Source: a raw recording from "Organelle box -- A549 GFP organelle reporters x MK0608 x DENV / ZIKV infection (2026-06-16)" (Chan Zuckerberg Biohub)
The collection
Live human lung adenocarcinoma A549 cells carry one GFP organelle marker and one mCherry virus reporter per well. They are uninfected or infected with dengue or Zika virus, and given MK-0608, a chemical inhibitor of viral genome replication, or its solvent DMSO, to compare infection and drug arms.

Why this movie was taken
It is one of 9 fields of the uninfected, drug-treated control (MK-0608, 30 µM); no virus was added. Top left: GFP-G3BP1, a stress granule marker, as a maximum projection that may not span the whole cell depth. Top right: label-free phase, one plane. Bottom left: mCherry reporter pAL40, a dengue infection sensor; from general knowledge, such sensors are anchored in the endoplasmic reticulum and move into the nucleus once cut by the viral protease. Bottom right: merge, GFP green, mCherry magenta. Spinning-disk confocal, 0.353 µm per pixel; four frames at 0, 6, 12 and 18 h after the first frame, so cells can move, divide or detach unseen between frames. Contrast is fixed, gamma 0.7; bright parts can saturate. Bleaching, drift and focus are uncorrected. Fields of one well may overlap and are not independent replicates.

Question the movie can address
Without virus but with the drug, how do the G3BP1 signal, the sensor signal and the cells look over 18 h, and does anything change?

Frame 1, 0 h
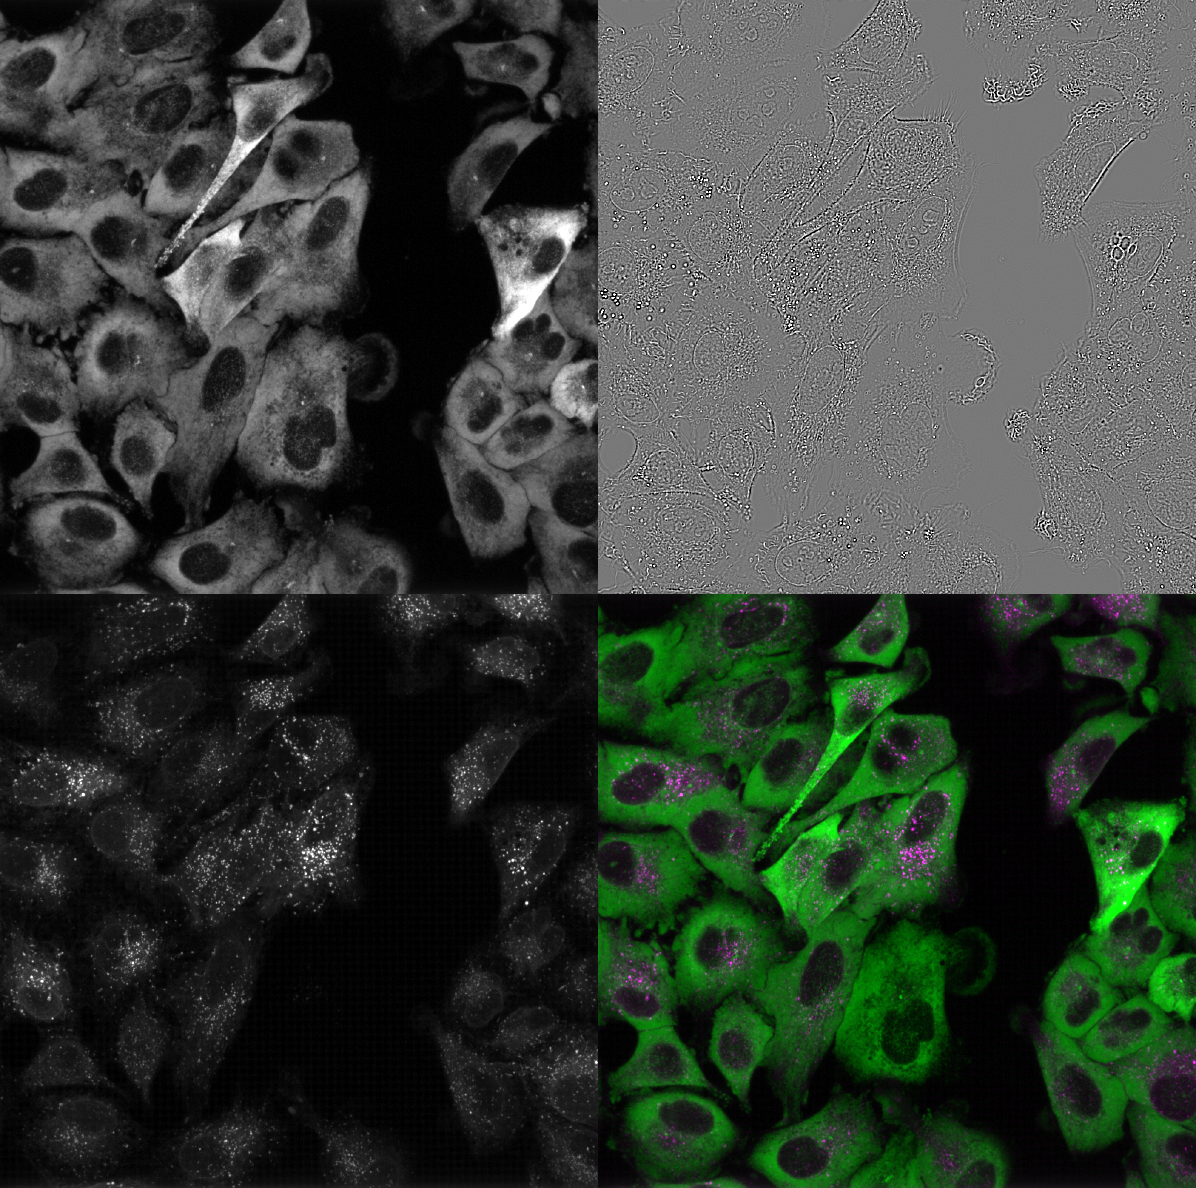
These A549 lung epithelial cells carry two readouts of infection, though no virus is present. G3BP1 binds RNA in the cytosol; in other work, when stress stalls translation and releases mRNA from ribosomes, it condenses with that RNA into stress granules. The dengue sensor should stay tethered to ER membrane until the viral protease cuts it, freeing mCherry to enter the nucleus. MK-0608 is a nucleoside analogue aimed at the viral RNA polymerase, so this arm asks whether the drug alone disturbs the cells or either reporter.

At the first time point most cells look unstressed: G3BP1 fills the cytoplasm diffusely and is largely kept out of nuclei, with only sparse small puncta in some cells. One slender cell has a bright, grainy process, which could be condensed G3BP1 or uneven cytoplasm in a thick, narrow extension. A bright neighbour across the gap contains vacuoles that exclude G3BP1, perhaps a sign of individual strain.

The sensor stays outside nuclei, as expected without protease, but gathers in perinuclear puncta more than an ER-like network; these may be aggregates or lysosomal mCherry. Its level varies, and one large cell with an indented nucleus shows almost none, so it could not report cleavage. The spread cells border open space they could migrate into.

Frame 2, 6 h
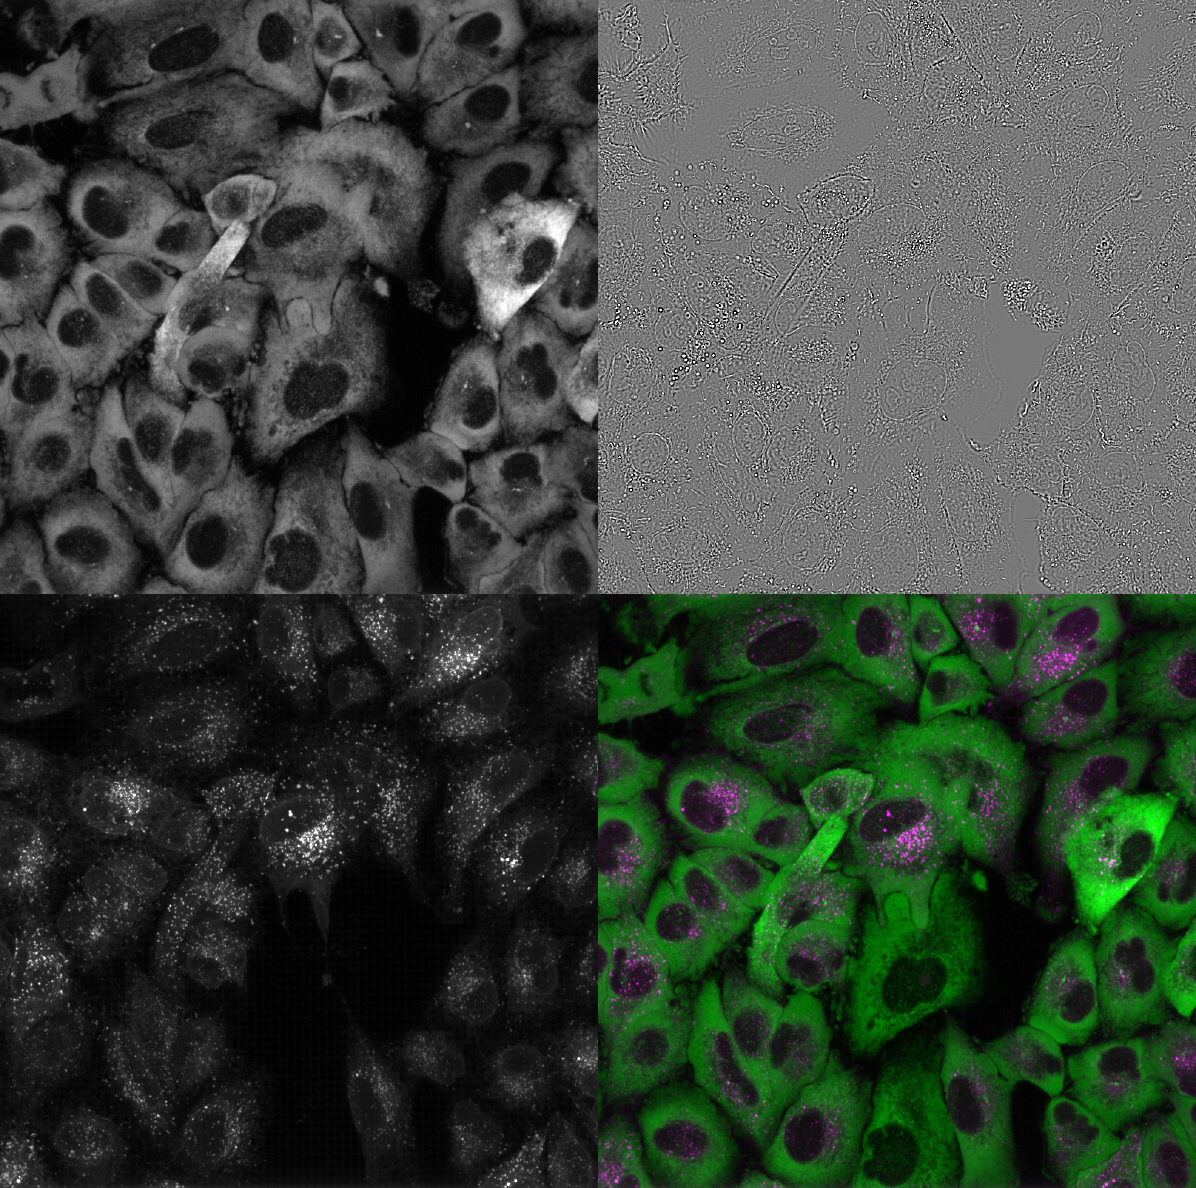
The A549 cells have spread and crawled into the open space, so bare or barely covered area falls from about 28% to 10% of the field and the drug has not stopped motility. They are also dividing: at the upper left edge an elongated cell holds two parallel G3BP1-excluding bars about 14 µm apart, and the sensor is excluded there too, as expected for chromosome sets separated in late anaphase or telophase. Close-set pairs elsewhere hint at earlier divisions; immigration from outside the field could also add cells.

G3BP1 remains diffuse and cytoplasmic, without widespread granules. The slender cell, or the bright wedge-shaped cell beside it at 0 h, now shows a broad, smoother process, weakening the case for lasting condensation there. The bright neighbour across the gap keeps its high G3BP1 but has fewer obvious vacuoles, so whatever strained it may have eased.

The sensor still gathers in perinuclear puncta and does not fill nuclei. A few puncta overlie one nucleus, probably vesicles above or below it rather than released mCherry. That cell pushes finger-like protrusions against or over the sensor-poor large cell, which remains almost sensor-free, suggesting stable low expression. A second sensor-poor cell now lies below it; a sensor-poor sliver at the field edge at 0 h was probably this cell, so it more likely moved in than arose by division.

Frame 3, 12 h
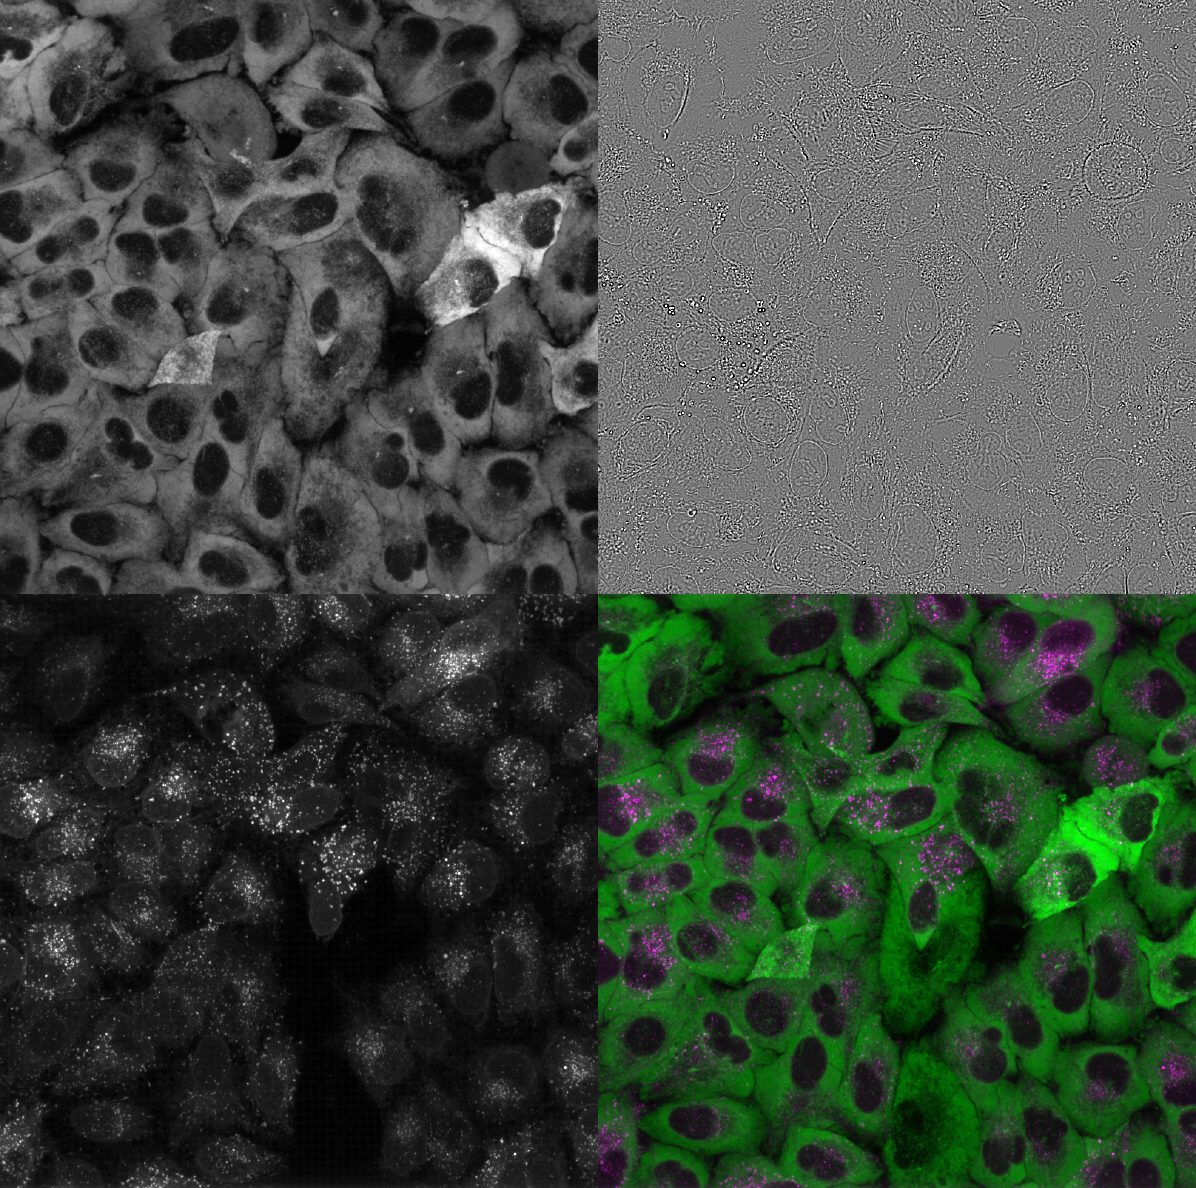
The A549 layer has kept growing and almost closed its gap, so the drug has blocked neither proliferation nor spreading. The high-G3BP1 cell is now two adjoining cells of similar brightness, probably daughters that shared its cytoplasm. Two cells appear to be in mitosis: a rounded one beside the bright pair, and a larger, still tapered one toward the upper left whose small dark bars coincide with a zone free of sensor puncta, probably chromosomes and spindle. In both, G3BP1 runs through the cell with no dark nucleus, as expected once the nuclear envelope breaks down. Several cells have lobed or clustered nuclei, but so did some at 0 h, and uninfected vehicle-treated cells of this experiment show them from the start, so the drug need not be the cause.

G3BP1 stays diffuse in most cells. Where the bright process lay, only a bright, grainy patch without a clear nucleus remains; it may be part of that cell wedged between or over neighbours. A ragged G3BP1-bright cluster at the border of the larger mitotic cell is isolated and could be a cell fragment. Grain in the bright pair could reflect uneven, abundant protein.

The sensor remains in perinuclear puncta, and faint nuclear rims fit an intact ER-anchored pool. A sensor-rich cell has moved onto the sensor-poor large cell, with the second sensor-poor cell still just beyond it.

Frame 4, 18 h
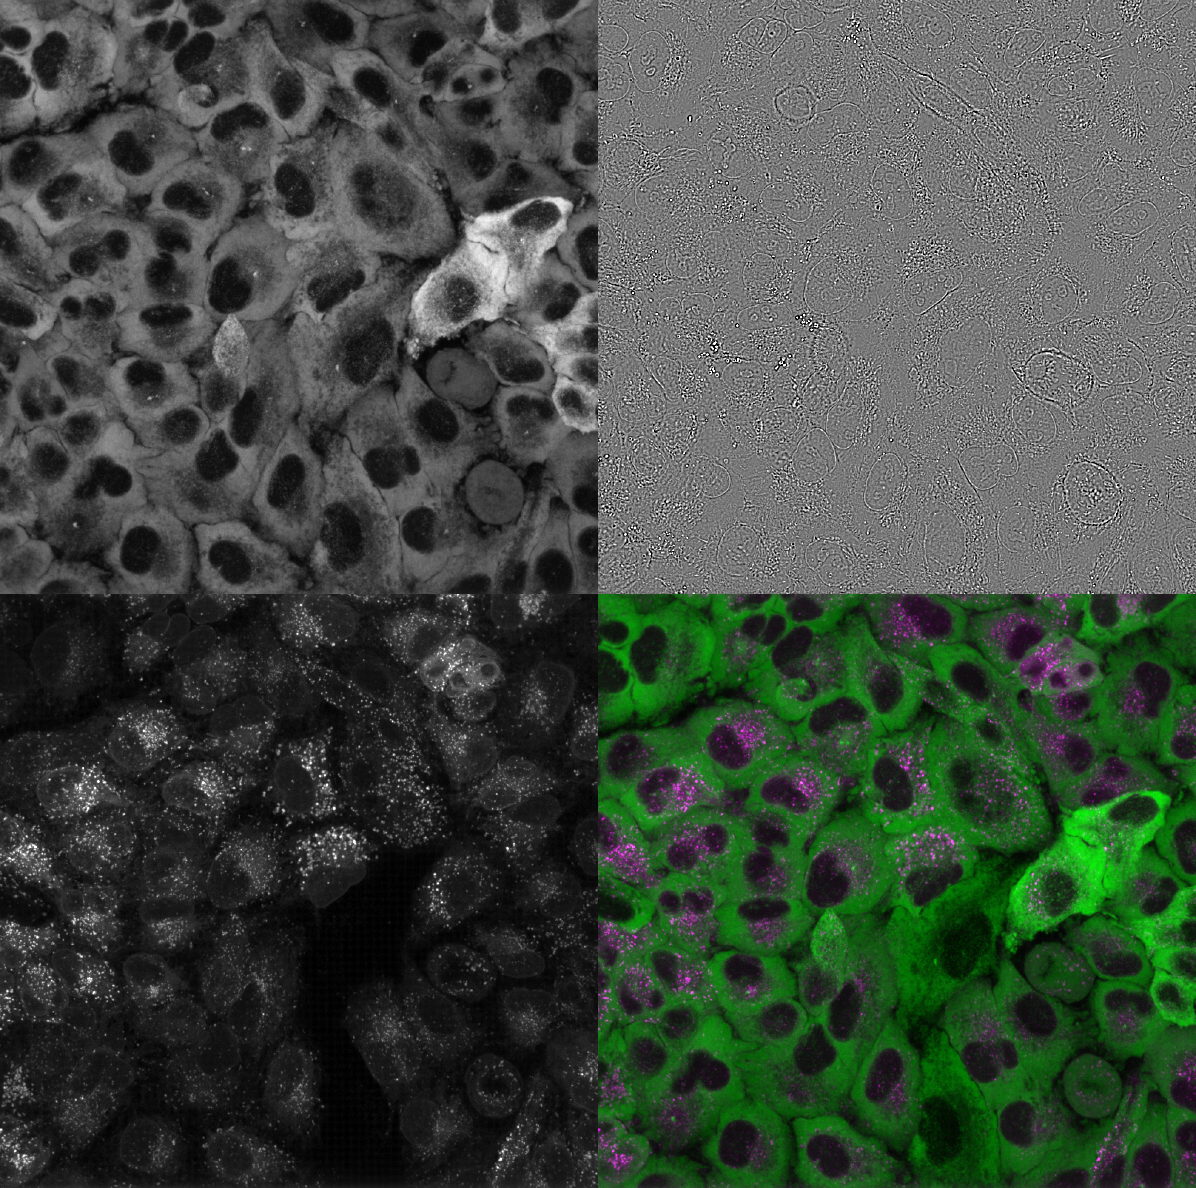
The A549 cells are still dividing after 18 h in this field, and nuclear number has roughly doubled since 0 h. Two rounded cells beside the former gap show even G3BP1 and no normal dark nucleus. Both contain a bar-like excluded zone, probably condensed chromosomes, and sensor puncta stay outside a clear central zone that probably holds the spindle. The rounded cell seen at 12 h is gone from its place, where two close nuclei now lie, so it probably divided. The gap is essentially closed, and the sensor-poor large cell reveals its own nucleus as the sensor-rich cell shifts off it.

G3BP1 stays diffuse, with only sparse puncta like those in uninfected vehicle-treated cells. The bright pair shows only fine grain, much weaker than the granules in dengue-infected cells of this experiment. The grainy patch persists as a spindle whose lower tip meets a nucleated cell, so it may be an exposed part of that cell or a fragment.

The sensor still surrounds nuclei without filling them. One sensor-bright area contains several round holes; sensor rims like nuclear envelopes favour small or fragmented nuclei over vacuoles. A small rounded body could be dying; both are isolated. The drug alone triggers neither reporter widely. In the dengue-infected, vehicle-treated field the same sensor fills most nuclei and some cells form bright G3BP1 granules, so both readouts work.

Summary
A549 cells keep G3BP1 in the cytosol, where it can condense with stalled mRNA under stress. The dengue sensor should stay on ER membrane until viral protease frees its mCherry. Without virus, neither system was broadly triggered. At 0 h the cells bordered a wide gap, with G3BP1 diffuse and the sensor in cytoplasmic, often perinuclear, puncta. By 6 h the cells had spread or moved into most of the gap, and by 18 h they formed a denser, essentially closed layer with roughly twice as many nuclei. Division contributed: one cell at 6 h held two separated chromosome-like bars, two cells at 12 h and two at 18 h looked mitotic, and the high-G3BP1 cell was followed by an adjoining bright pair at 12 h. Grainy G3BP1 stayed limited to a few bright cells or pieces, with sparse puncta elsewhere. At 18 h one sensor-bright area contained round holes with sensor rims, probably small or fragmented nuclei.

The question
The movie, read beside its controls, answers most of it. All four frames show mostly diffuse, cytoplasmic G3BP1 without widespread granules, and a punctate sensor that does not fill nuclei: its nuclear level stays at about 0.85 to 0.9 of the surrounding cytoplasm. What clearly changed was the cell layer, which closed its gap (bare or barely covered area about 28, 10, 3 and 2% of the field) while cells kept dividing. Two uninfected DMSO fields look alike in both reporters and also fill in, whereas in one dengue-infected DMSO field the sensor fills most nuclei and some cells form bright G3BP1 granules by 18 h. Thus 30 µM MK-0608 did not visibly cause broad stress granule formation, sensor release or cell loss in this field. Brief granules could form and dissolve between frames, small condensates may be missed, and so few fields cannot exclude a modest drug effect on growth. Sensor-poor cells could not report cleavage.

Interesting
Two adjacent sensor-poor cells persist from 6 to 18 h. A sensor-poor sliver at the field edge at 0 h suggests that the second already existed and moved in, so they need not be daughters born in the movie; they could still descend from one cell that lost or silenced the sensor gene. Confidence in low expression is high, in kinship low. Frequent imaging, then sorting and PCR for the transgene, would test this.

Lobed or clustered nuclei are present from 0 h, and in uninfected DMSO cells too. They probably belong to this cell line or culture rather than to the drug, though a change in their frequency was not measured. Confidence in a drug effect is low. DNA and lamin staining, counted blind across DMSO and drug wells, would test it.

The sensor sits mainly in puncta, also in DMSO cells, and the mitotic-looking cells keep theirs around a clearer interior. The puncta could be lysosomal mCherry that survives sensor breakdown, since mCherry keeps its fluorescence in lysosomes (PMC3931630). In the dengue field puncta remain beside mCherry-filled nuclei, which fits a pool the protease does not release. Confidence is high for puncta, low for identity. LAMP1 and ER co-imaging, plus blots for mCherry fragments, would test it.

